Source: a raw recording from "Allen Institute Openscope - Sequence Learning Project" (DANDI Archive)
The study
Head-fixed mice on a running wheel passively watch three 2 s greyscale natural movie clips (A, B, C) while two-photon imaging covers four visual cortical areas at two depths each. Training sessions repeat A-B-C for 50 minutes, then 20 minutes of random order. It asks whether cortical neurons come to predict a learned sequence, and whether this is common to several areas.

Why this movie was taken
It is one of many recordings, not chosen for what it shows. Awake male mouse 703100 (135 days, Cux2-CreERT2;Camk2a-tTA;Ai93(TITL-GCaMP6f)) is in a training session with no earlier one on record, 18 min in, repeats 182-192 of 500. Area AM, 264 µm deep. GCaMP6f in upper-layer excitatory neurons brightens when a cell fires. Left: fluorescence. Right: same field as dF/F against each pixel's median in this clip, 0% black to +67% white; flickering speckle is noise. 161 frames, 0 to 59.58 s, 4 raw frames averaged into each (about 0.37 s); motion-corrected, smoothed; pixels 1.21 µm; no scale bar. Clips run back to back with no grey screen: A starts at 2.9 s, B at 4.9 s, C at 6.9 s, repeating about every 6 s. Mean running speed is 14-22 cm/s throughout.

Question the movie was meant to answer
Which cells in this field change in brightness, when, and does their activity bear any relation to the clips?

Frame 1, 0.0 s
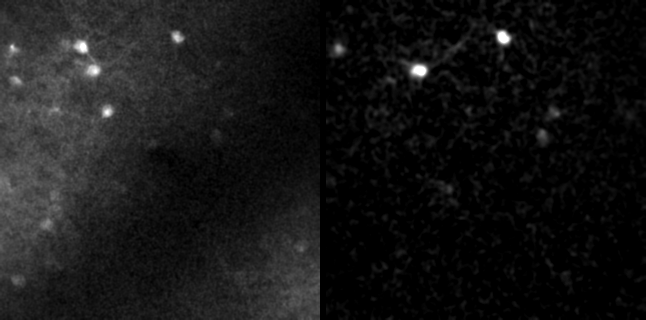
The system is a sparse set of excitatory neurons 264 µm down in visual area AM, a higher visual area, probably layer 2/3 pyramidal cells near its deeper edge. Spikes open voltage-gated calcium channels, calcium binds GCaMP6f and the soma brightens within tens to hundreds of milliseconds, then fades over roughly a second, so brightness lags and outlasts firing. Visual input, local recurrent connections, feedback and running all drive such cells. The experiment asks whether firing locks to clip A, B or C and, with repetition, comes to anticipate the next one; about 180 repeats have already passed.

At this moment clip B is on screen and the mouse is running. Two neurons are strongly active: the lower cell of the close upper pair and the isolated cell near the top edge both saturate the dF/F scale. A faint process stretches between them. It is probably dendrite carrying calcium too, but either cell, or both, could own it. A cell at the left edge and two dim cells right of centre are weakly raised. The pair's upper partner and the bright cell below it sit near their medians, so high resting fluorescence does not mean firing. The dark diagonal band is probably the shadow of an overlying vessel, which would hide cells there. One frame cannot tie any of this to clip B.

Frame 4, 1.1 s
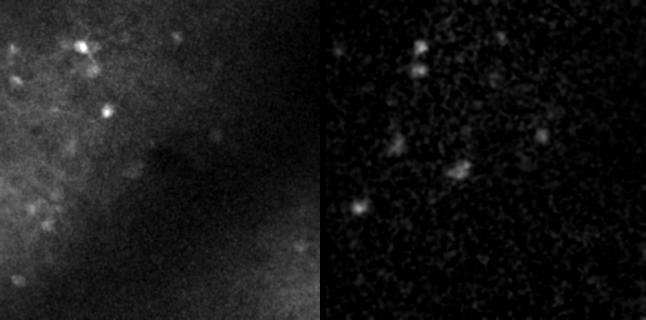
The active set turns over within about a second, around the cut from clip B to clip C at about 0.9 s. The two strongly active neurons have probably stopped firing or slowed sharply: the top-edge cell stays saturated at 0.4 s and is near its median by 1.1 s, while the pair's lower cell fades slightly later. This is roughly the pace at which calcium extrusion and GCaMP6f unbinding end a transient. The dendrite-like process fades before either soma, as a thin, high-surface process would, though its weak signal may simply have sunk into noise.

By 0.7 s, two other cells have risen, one toward the lower left and a blurred one beside the vessel shadow, probably partly out of focus. A diffuse patch left of centre becomes clearer by 1.1 s, as does a separate cell about 17 µm beside the pair's upper member, which itself stays at its median. The first two probably began firing late in B, since a response to C would hardly reach AM and the indicator this early, but the averaged frame may straddle the cut. Anticipation of C, a late-B response or spontaneous firing all remain possible until later repeats.

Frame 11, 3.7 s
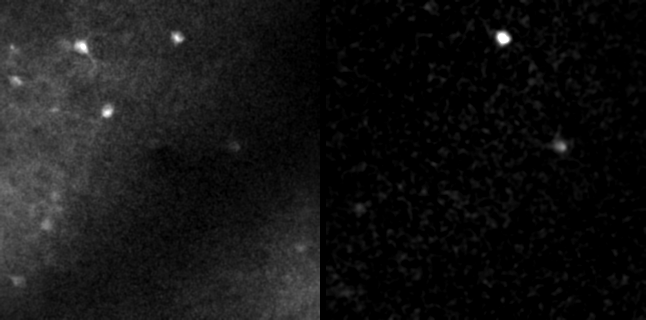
Firing passes through successive small groups of neurons during clip C and into A, which starts at 2.9 s. A cell between the upper pair and the top-edge cell jumps to saturation by 1.5 s, about 0.6 s into C, stays high through 2.6 s and is gone by 3.7 s. The abrupt rise suggests a burst, and the plateau further spikes, since one brief burst should already be fading.

The top-edge cell, probably the one active during B, rises at 1.9-2.2 s, dips by 2.6 s and saturates again by 3.4 s. The second rise looks like renewed firing near A's onset. Activity in all three clips argues against preference for a single clip, though it could follow particular scenes, or running.

The pair's lower cell, its small neighbour and the vessel-side patch fade by about 1.9 s. A right-of-centre cell peaks at 1.5 s. The lower-left cell fires again at 2.6 s, about 1.7 s into C and more strongly than before, and outlasts the cut to A. A different cell right of centre appears by 3.4 s, late enough to be a response to A. One pass cannot separate visual drive from spontaneous firing.

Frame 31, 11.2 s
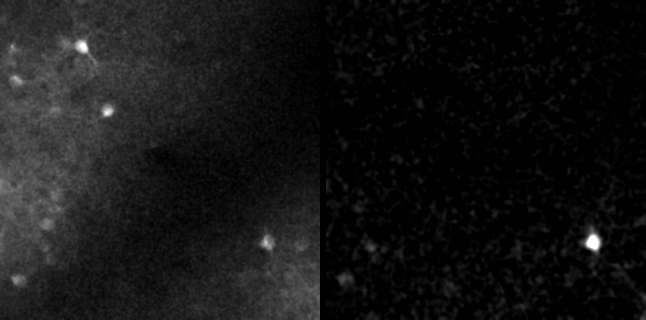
Some cells now repeat their place in the sequence, the first hint of stimulus-locked firing. The top-edge cell is quiet late in A (4.8 s) but strongly raised 0.7 s into B (5.6 s) and saturated until the end of the clip, as in the previous B, then fades after C begins. The cell between it and the upper pair is up again 0.5 s into C, matching its earlier onset, though weaker, and still raised at 8.6 s. The vessel-side and left-of-centre patches faintly return near the B-C cut. This favours responses to particular scenes, but two passes could coincide by chance, and recurrence alone does not show prediction.

Other neurons fire without repeating. A cell touching the bright one below the upper pair bursts from 4.1 to 4.8 s, 1.2-1.9 s into A. Just after it, a second cell to its left fires so strongly at 4.8 s that its dendrites light up, probably through backpropagating spikes opening calcium channels. Both are silent or nearly so at the same phase of the next A. A lower-left cell peaks at 10.1 s. A lower-right cell rises then and saturates by 10.4 s and again at 11.2 s, starting before B, yet was silent late in the previous A.

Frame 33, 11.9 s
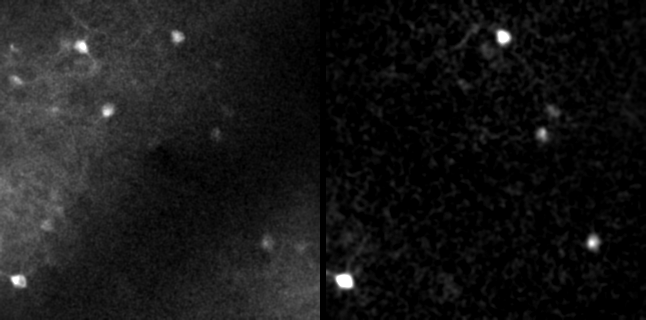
The top-edge cell fires again midway through B. It is silent at 11.2 and 11.5 s but saturated at 11.9 s, about 1.0 s into the clip. It has now been strongly active near this point in all three B showings, which strengthens the case for a response to a particular scene. Two cells right of centre also rise, the lower by 0.6 s into B and its neighbour by 1.0 s, probably the same two weakly raised at 0.0 s. No member of the close upper pair joins strongly, so only part of that first pattern recurs.

The lower-left edge cell bursts between 11.2 and 11.5 s, and its branching dendrites light up several soma diameters away. By 11.9 s the branches have mostly faded while the soma stays saturated, as expected if thin dendrites clear calcium faster. Backpropagating spikes probably carried the signal, though local dendritic spikes could contribute. The lower-right cell is decaying, so its firing has probably slowed or stopped.

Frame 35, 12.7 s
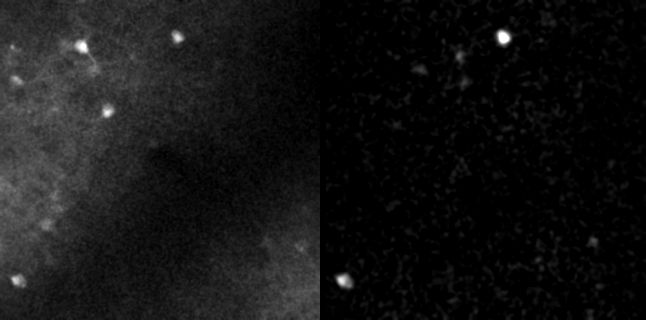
The top-edge cell's response to this B peaks and then begins to decay before the clip ends. It saturates the dF/F scale from 11.9 to 12.7 s, but its underlying fluorescence climbs to about 150% above baseline at 12.3 s, 1.4 s into B, and is down to about 100% by 12.7 s. Firing probably ran from about 0.8 to 1.4 s into the clip and then stopped or slowed. The apparent plateau is therefore partly calcium clearing from above the scale's ceiling, not continued spiking.

Most other cells are falling silent. The two right-of-centre cells nearly vanish within 0.4 s, suggesting only a few spikes each. The lower-right cell fades to a trace. The lower-left edge cell dims more slowly, as its larger calcium load is cleared with little or no new firing.

A cell below and to the right of the upper pair rises briefly at 12.3 s and is weak again by 12.7 s, when the pair's lower cell and another, blurred neuron toward the top-edge cell are faintly raised. That blurred neuron also brightened late in the two previous B showings. These weak signals precede C's onset at 12.9 s, so they are not responses to this C, but late-B drive or spontaneous spikes would explain them as well as anticipation.

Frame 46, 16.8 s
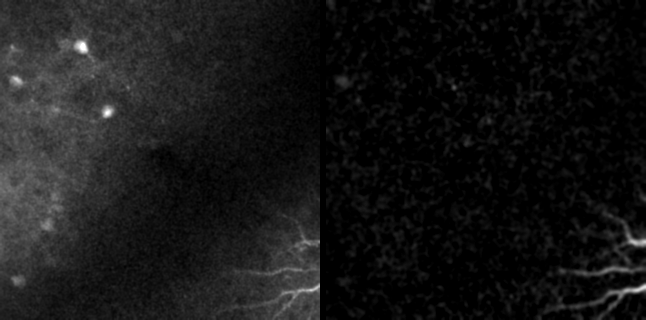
The cell between the upper pair and the top-edge cell fires early in C for the third showing running. It is silent at 12.7 s, just before C starts at 12.9 s, strongly raised at 13.4 s and nearly back to its median by 14.9 s. As the top-edge cell has faded by 13.4 s, the late-B-to-early-C handover repeats. This favours visual drive by successive scenes; the silence just before C gives no sign of anticipation in this cell.

Through A, from 14.9 s, the field goes mostly quiet as the lower-left edge cell loses its calcium. Then, between 16.0 and 16.8 s, several dendrites light up at the lower right. They thicken toward the field's edge, so they probably belong to one or more neurons whose somata lie just outside. Strong bursting with backpropagating spikes could fill them, though dendritic spikes could contribute. Their signal precedes B, but no matching dendritic event was noted late in earlier A showings, so there is no evidence yet that they track the sequence.

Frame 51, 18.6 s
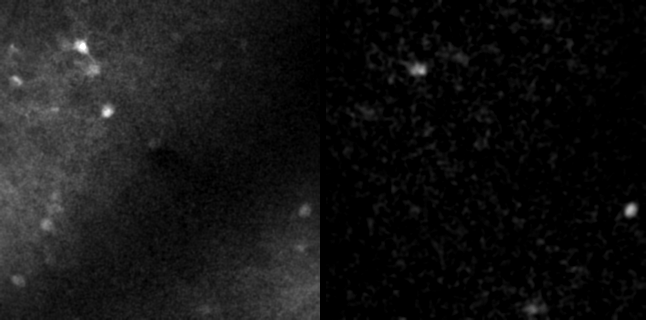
The off-field neuron or neurons at the lower right probably stop firing about 0.8 s into B. Their dendrites stay strongly raised across the A-B cut, through 17.5 s, suggesting sustained spiking or dendritic spikes rather than one burst, then collapse within about 0.4 s as thin branches clear calcium. As they fade, a soma just above them at the field's edge rises by 17.9 s, peaks at 18.2 s and declines. This order argues against that soma being their source. A small axial brain shift could exaggerate the exchange, though bright somata elsewhere hold steady.

The top-edge cell shows no strong response by 1.7 s into B, after being active near this phase in three showings. Its drive by the clip is therefore unreliable, or the earlier match was partly chance. The upper pair's lower cell does rise at 18.6 s, recalling its weak late-B signal at 12.7 s. It precedes C, but that alone is not evidence of anticipation.

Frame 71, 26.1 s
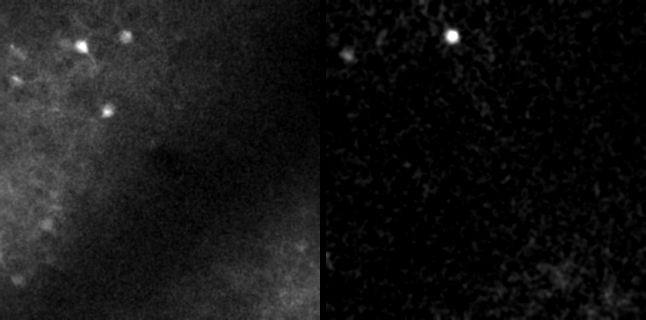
The most reliable stimulus-locked neuron so far fires early in C again, now in all five C showings. The cell between the upper pair and the top-edge cell saturates at 19.7 s, is silent from 21.2 s to C's onset at 24.9 s, and saturates again by 26.1 s. This favours drive by a scene in C; strong running without such firing in between makes running alone a poor explanation, and the cell still shows no firing that anticipates C.

The top-edge cell, by contrast, stays at baseline through the whole of the B that starts at 22.9 s, its second skipped showing in a row. Its drive by B is therefore unreliable. The upper pair's lower cell does rise late in this B (24.2-24.6 s) and fades in C, again before the cut.

Midway through A, the cell touching the bright one below the upper pair bursts at 22.0-22.7 s and fades by 23.5 s. It also fired midway through the first A but not in the two between, so its response is occasional. The vessel-side patch faintly returns at the B-C cut.

The right-edge soma dips after 18.2 s and saturates again from 19.4 s, 0.5 s into C, before decaying by 21.2 s, so it fired a second time rather than stopping.

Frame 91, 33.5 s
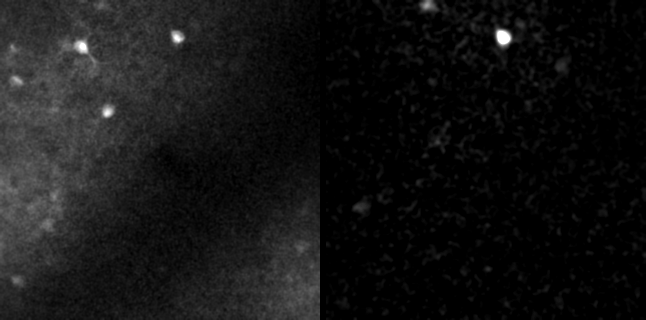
Two parts of the B-to-C sequence recur. The top-edge cell saturates again 0.9 s into B (29.8 s), with faint processes nearby that may be its dendrites, so its two misses near 18 and 24 s were skipped trials rather than lost drive. One right-of-centre cell is raised then too, probably one of those active midway through earlier B showings. The upper pair's lower cell is barely raised at 29.8 s, peaks near saturation at 30.5 s and is already declining at the cut to C (30.9 s), recalling its late-B activity at 12.7, 18.6 and 24.6 s. A late scene in B explains this as well as anticipation would. The early-C cell is silent at C's onset, peaks weakly at 31.7 s and is still raised at 32.4 s, its sixth response.

The top-edge cell fades through early C, then saturates again 0.6 s into A, matching 3.4 s; this second field of firing seems occasional.

At the left edge, a bright structure is raised at 27.2 s and gone by 28.7 s, when a curved process lights up without a visible soma, probably a dendrite of an off-field neuron. Among the lower-left cells, most take turns without obvious repetition, but one rises at 32.4 s, 1.5 s into C, close to the phase at which it fired at 2.6 and 14.5 s.

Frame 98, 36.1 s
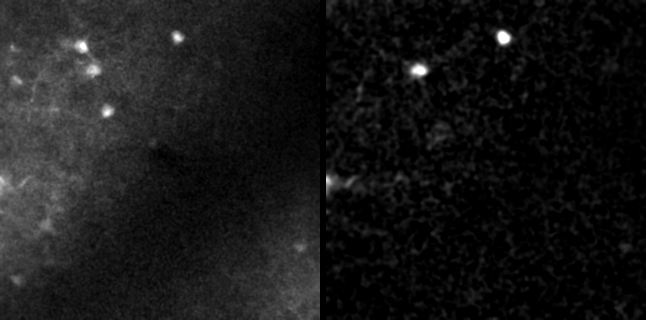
Part of the mid-B group seen at 0.0 s fires together again. The top-edge cell decays from its burst in A to a faint signal by 34.3 s, then saturates by 35.4 s, about 0.5 s into B and earlier than in several other showings, and stays high. The upper pair's lower cell climbs from 35.7 s to saturation at 36.1 s, 1.2 s into B. That nearly matches its phase in the first frame and is well before C, so scene drive with variable latency fits better than anticipation of the cut.

The cell touching the bright one below the upper pair bursts at 34.3 s, 1.4 s into A, close to its phase at 4.5 and 22.3 s; a dendrite lights briefly, probably through backpropagating spikes. This occasional response now looks clip-related.

A cell directly below the top-edge cell, quiet until now, begins to fire late in A. It is strongly raised at 34.6 s, stays high across the cut and fades by 35.7 s. It lies about 55 µm from the lower of the right-of-centre cells active in earlier B showings, so it is not that cell. Because it rises before B, a late scene in A, spontaneous firing or anticipation of B remain possible. A left-edge structure and curved process light up from 35.7 s.

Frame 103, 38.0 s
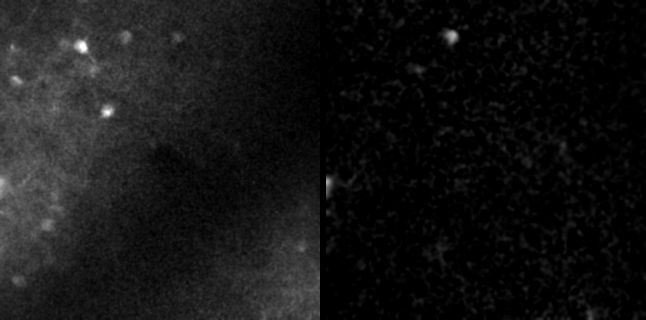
The late-B to early-C handover runs again. The early-C cell is silent at the cut (36.9 s), faintly raised 0.3 s into C, saturated at 37.6 s and declining by 38.0 s. This is probably its seventh response in seven showings, and the delay after C's onset fits visual drive, with no detectable anticipatory firing. As it rises, the top-edge cell decays from saturation at 36.5 s to a trace, so it probably stopped firing late in B.

The upper pair's lower cell dims at 36.5 s, brightens again at the cut, then fades in C. The rebound suggests a second burst, in the late-B phase where it was active before 12.9, 18.9 and 30.9 s. A late-B scene remains the simplest cause, but this cell is the better candidate for anticipation.

At the left edge, the bright structure and curved process fade, then relight together at 37.6 s with a longer branch. Their joint signal suggests one neuron, perhaps with its soma at the border. A right-edge soma flashes only at 36.5 s.

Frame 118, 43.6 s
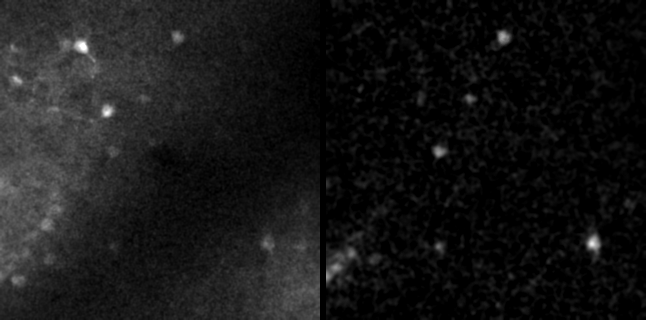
The mid-to-late-B group fires again. The top-edge cell, saturated 0.9 s into A in what is now its third noted burst in that clip, falls to its median at B's onset, then saturates from 41.7 s past the end of B, with fluorescence peaking at 42.1 s (1.2 s into B). The separate peaks indicate renewed firing. The upper pair's lower cell rises in the second half of B and is nearly gone early in C, so its activity again precedes the cut.

The cell directly below the top-edge cell is silent at 39.8 s, raised at 40.2 s and saturated at 40.6 s, so it began firing about 1.3 s into A. It stays high across the cut and then decays over more than a second. This repeats its phase of one cycle earlier, near 34.6 s. A late-A scene or anticipation of B could explain it; it had shown no such response in earlier A showings. A weaker cell just above it rises at 41.0 s.

The early-C cell is silent 0.7 s into C, so its response is late or missed this time. Instead a lower-right neuron saturates, out of phase with its pre-B burst near 11 s, if it is the same cell.

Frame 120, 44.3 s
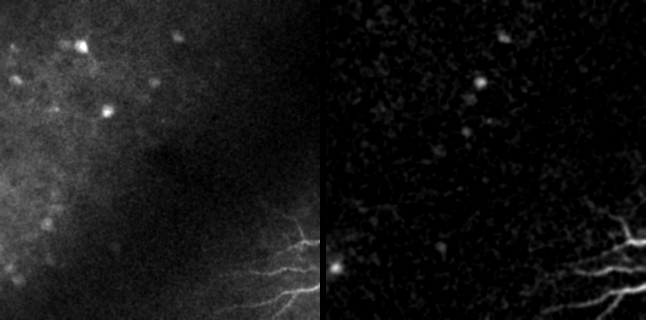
The off-field neuron or neurons at the lower right fire strongly again, but at a different point in the sequence. Their dendrites, barely hinted at 1.0 s into C, are brightly loaded with calcium over several branches by 1.4 s. The near-simultaneous rise suggests a burst with backpropagating spikes, perhaps with dendritic spikes. The earlier event spanned late A into B, so together the two argue against locking to one clip phase. As the branches light, the lower-right soma drops from saturation to a trace, so it is unlikely to be their source.

The early-C cell stays at baseline 1.0 and 1.4 s into C, by which phase it had fired in every earlier showing, so it now seems to be missing a response. The cell that brightens instead lies about 65 µm away, below and between the upper pair and the top-edge cell; it flickered once before, midway through B at 23.8 s. Several other dim cells near it rise and fade one after another in this C. The top-edge cell keeps decaying. At the lower-left edge, a compact soma brightens as its neighbours fade, continuing the unpatterned turnover there.

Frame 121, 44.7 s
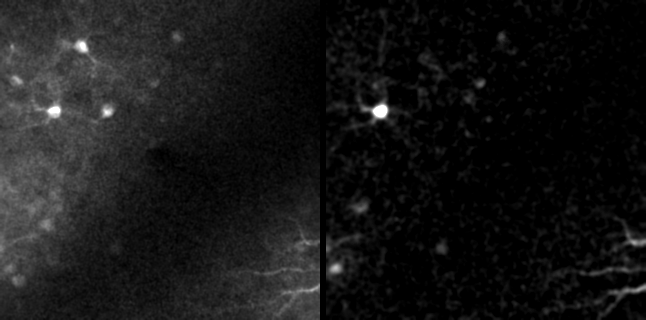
A neuron left of the bright cell below the upper pair fires a strong burst 1.8 s into C. Its soma is near its median at 44.3 s and saturated by 44.7 s, with several dendrites radiating from it loaded with calcium within the same 0.4 s, probably by backpropagating spikes. It is the cell whose dendrites lit up in the same way at 4.8 s, late in the first A, so its strongest bursts do not share a clip phase. This one comes about 0.2 s before A begins, so this A did not cause it. A late scene in C, spontaneous firing or anticipation of A could; no earlier late-C burst has been noted in this cell, so one event cannot separate them. Faint processes also sharpen near the upper pair without a matching soma rise; they may be more distant branches of the bursting cell.

The early-C cell is still silent, so it has skipped this showing. The brief signal in the cell well below it has already dimmed, suggesting few spikes. The lower-right dendrites remain raised but are losing signal first in their thinner branches, consistent with slowing or ended firing and calcium clearance.

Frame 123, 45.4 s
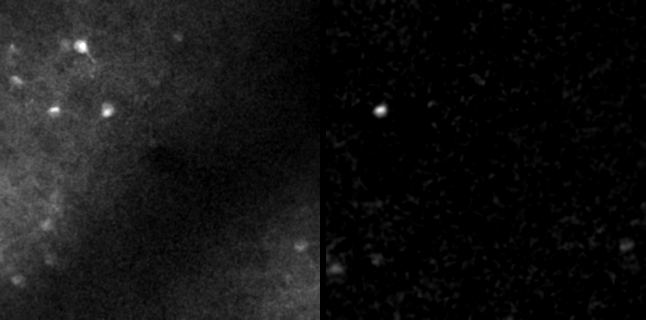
Firing subsides across the field as C gives way to A at about 44.9 s. The neuron that burst late in C stays saturated at 45.1 s after losing its dendritic signal, then dims clearly by 45.4 s. This fits a burst that has ended or slowed sharply, with thin dendrites clearing calcium before the soma. The small cell that flickered in mid-C fades, and the top-edge cell returns to its median. By 0.5 s into A, the top-edge cell shows no sign of its occasional A burst. The early-C cell has passed the whole of this C without a detectable response, its first miss in eight showings.

The off-field neuron's lower-right dendrites collapse to a trace within 0.4 s, and a soma near the right edge is weakly raised by 45.4 s. The sequence resembles the exchange seen near 18 s, but this soma lies about 45 µm from the one that rose then. Steady somata and tissue texture elsewhere favour real turnover between neurons over a shift of the imaging plane. Nothing here yet looks like a response to A.

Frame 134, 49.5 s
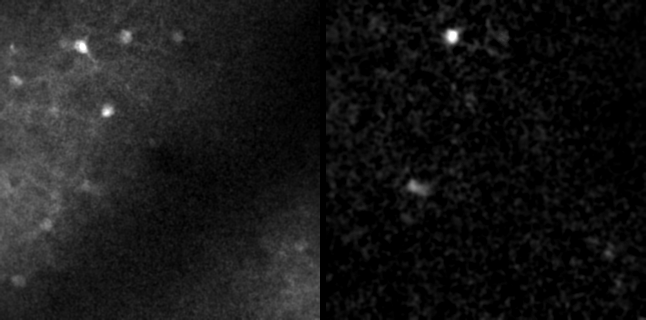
The best-supported B-to-C sequence runs again. The top-edge cell, silent as B begins near 46.9 s, is strongly raised by 47.7 s, broadens at 48.0 s with a faint curved process that may be its dendrite, and is down to a trace by 49.5 s. The early-C cell, near its median at 48.8 s, saturates 0.6 s into C, so it has responded in eight of nine C showings and recovered after the skipped one. Scene-driven firing explains this handover without anticipation. The upper pair's lower cell shows no late-B rise, so that possible anticipatory activity is unreliable.

The neuron that burst late in C dims during A, then fires again as A gives way to B (46.9 s), too soon for B to have driven it. That is close to the phase of its burst in the first A, but with the late-C burst between them the cell is not tied to one phase. A right-edge soma is high at 45.8-46.2 s, low at 46.9 s and raised at 47.7 s, which fits separate bursts. Two small neighbouring cells near the vessel shadow, about 50 µm from the left-of-centre patch of earlier B-C cuts, rise in C; each had fired early in C before, one near 2 s and one near 13.8 s.

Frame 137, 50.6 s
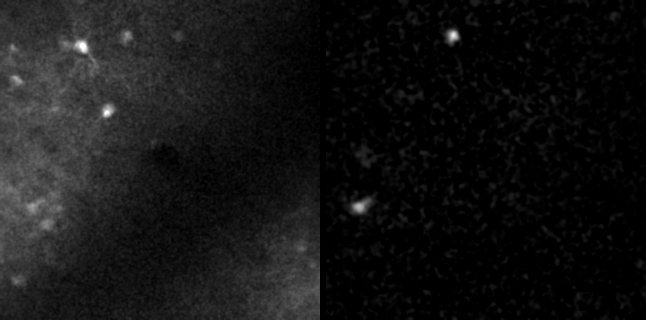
The early-C cell keeps firing well past the start of C, while another neuron joins late in the clip. The early-C cell stays near its peak at 49.5, 49.9 and 50.3 s and is only slightly dimmer at 50.6 s, 1.7 s into C. A single brief burst would normally be fading by then, so further spikes probably sustain it, as in its plateau in the first C. The onset of this cell's response, when it responds, recurs more consistently than its strength or duration.

The two neighbouring cells near the vessel shadow fade by 50.6 s, the left one first. A lower-left neuron rises from 50.3 to 50.6 s with a short extension, probably a proximal dendrite. It has now fired 1.5-1.8 s into C in five showings (2.6, 14.5, 32.4, 44.7 and 50.6 s), and sometimes around the B-C cut as well, so a late-C scene may drive it part of the time. Its firing precedes A, so anticipation or spontaneous activity cannot be excluded. The neuron that burst 1.8 s into the previous C is still silent near that phase.

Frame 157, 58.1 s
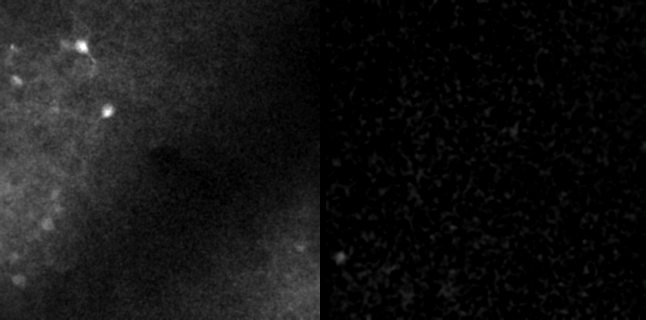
The early-C cell responds once more, so it has fired in nine of ten C showings, this time late and weakly. It is at its median 1.5 s into B (54.4 s), modestly raised 0.6 s into C (55.5 s), highest 1.3 s into C (56.2 s) and nearly gone by 57.0 s. Variable latency and gain fit scene drive, again without anticipation.

The top-edge cell saturates 0.5-0.9 s into A (51.4-51.8 s), its fourth noted A burst, but never rises in the B that follows, its third skipped B. It is also silent 1.2 s into the next A, so its A firing remains occasional. The cell directly below it rises weakly late in A (52.5 s), as it did near 34.6 and 40.2 s.

The bright, usually steady cell below the upper pair fires at 53.6-54.0 s, with processes radiating from it, so it is a living, responsive neuron. A beaded process rising from it lights again in C and may be its dendrite, or the early-C cell's.

The lower-left neuron from 50.6 s fires around the B-C cut, while a lower-left edge cell saturates 0.1 s into A, too soon for A to have driven it. A lower-right soma is raised late in B. Spontaneous or state-related firing may dominate these cells.

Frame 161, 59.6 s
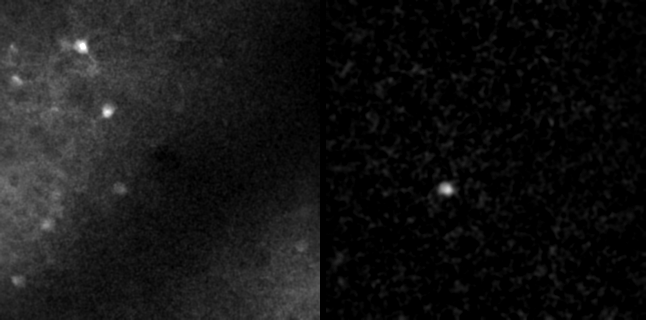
The field stays sparsely active from late A into B, with firing passing between single neurons. The cell directly below the top-edge cell rises by 58.5 s, about 0.4 s before B, and fades through 59.2 s. It has now fired late in four of the last five A showings (near 34.6, 40.2, 52.5 and 58.5 s) after none in the first five. A late-A scene whose drive has grown or varied explains this as readily as anticipation of B. Two lower-left cells are weakly raised at 58.5 s and then fade, continuing their turnover without a clear phase.

A compact soma beside the vessel shadow jumps from near its median at 59.2 s to strongly raised at 59.6 s, 0.7 s into B, probably a short burst. The same spot was only faintly raised at a similar phase of B at 0.0 and 35.7 s, so B may drive it weakly and rarely. The top-edge cell is still silent, though the clip ends too early to call this a skipped response.

Over ten cycles, the early-C cell, with nine responses, has the best-supported strong link to the clips; the top-edge cell, with three skipped B showings and firing in A, is less reliable. Neither shows convincing prediction.

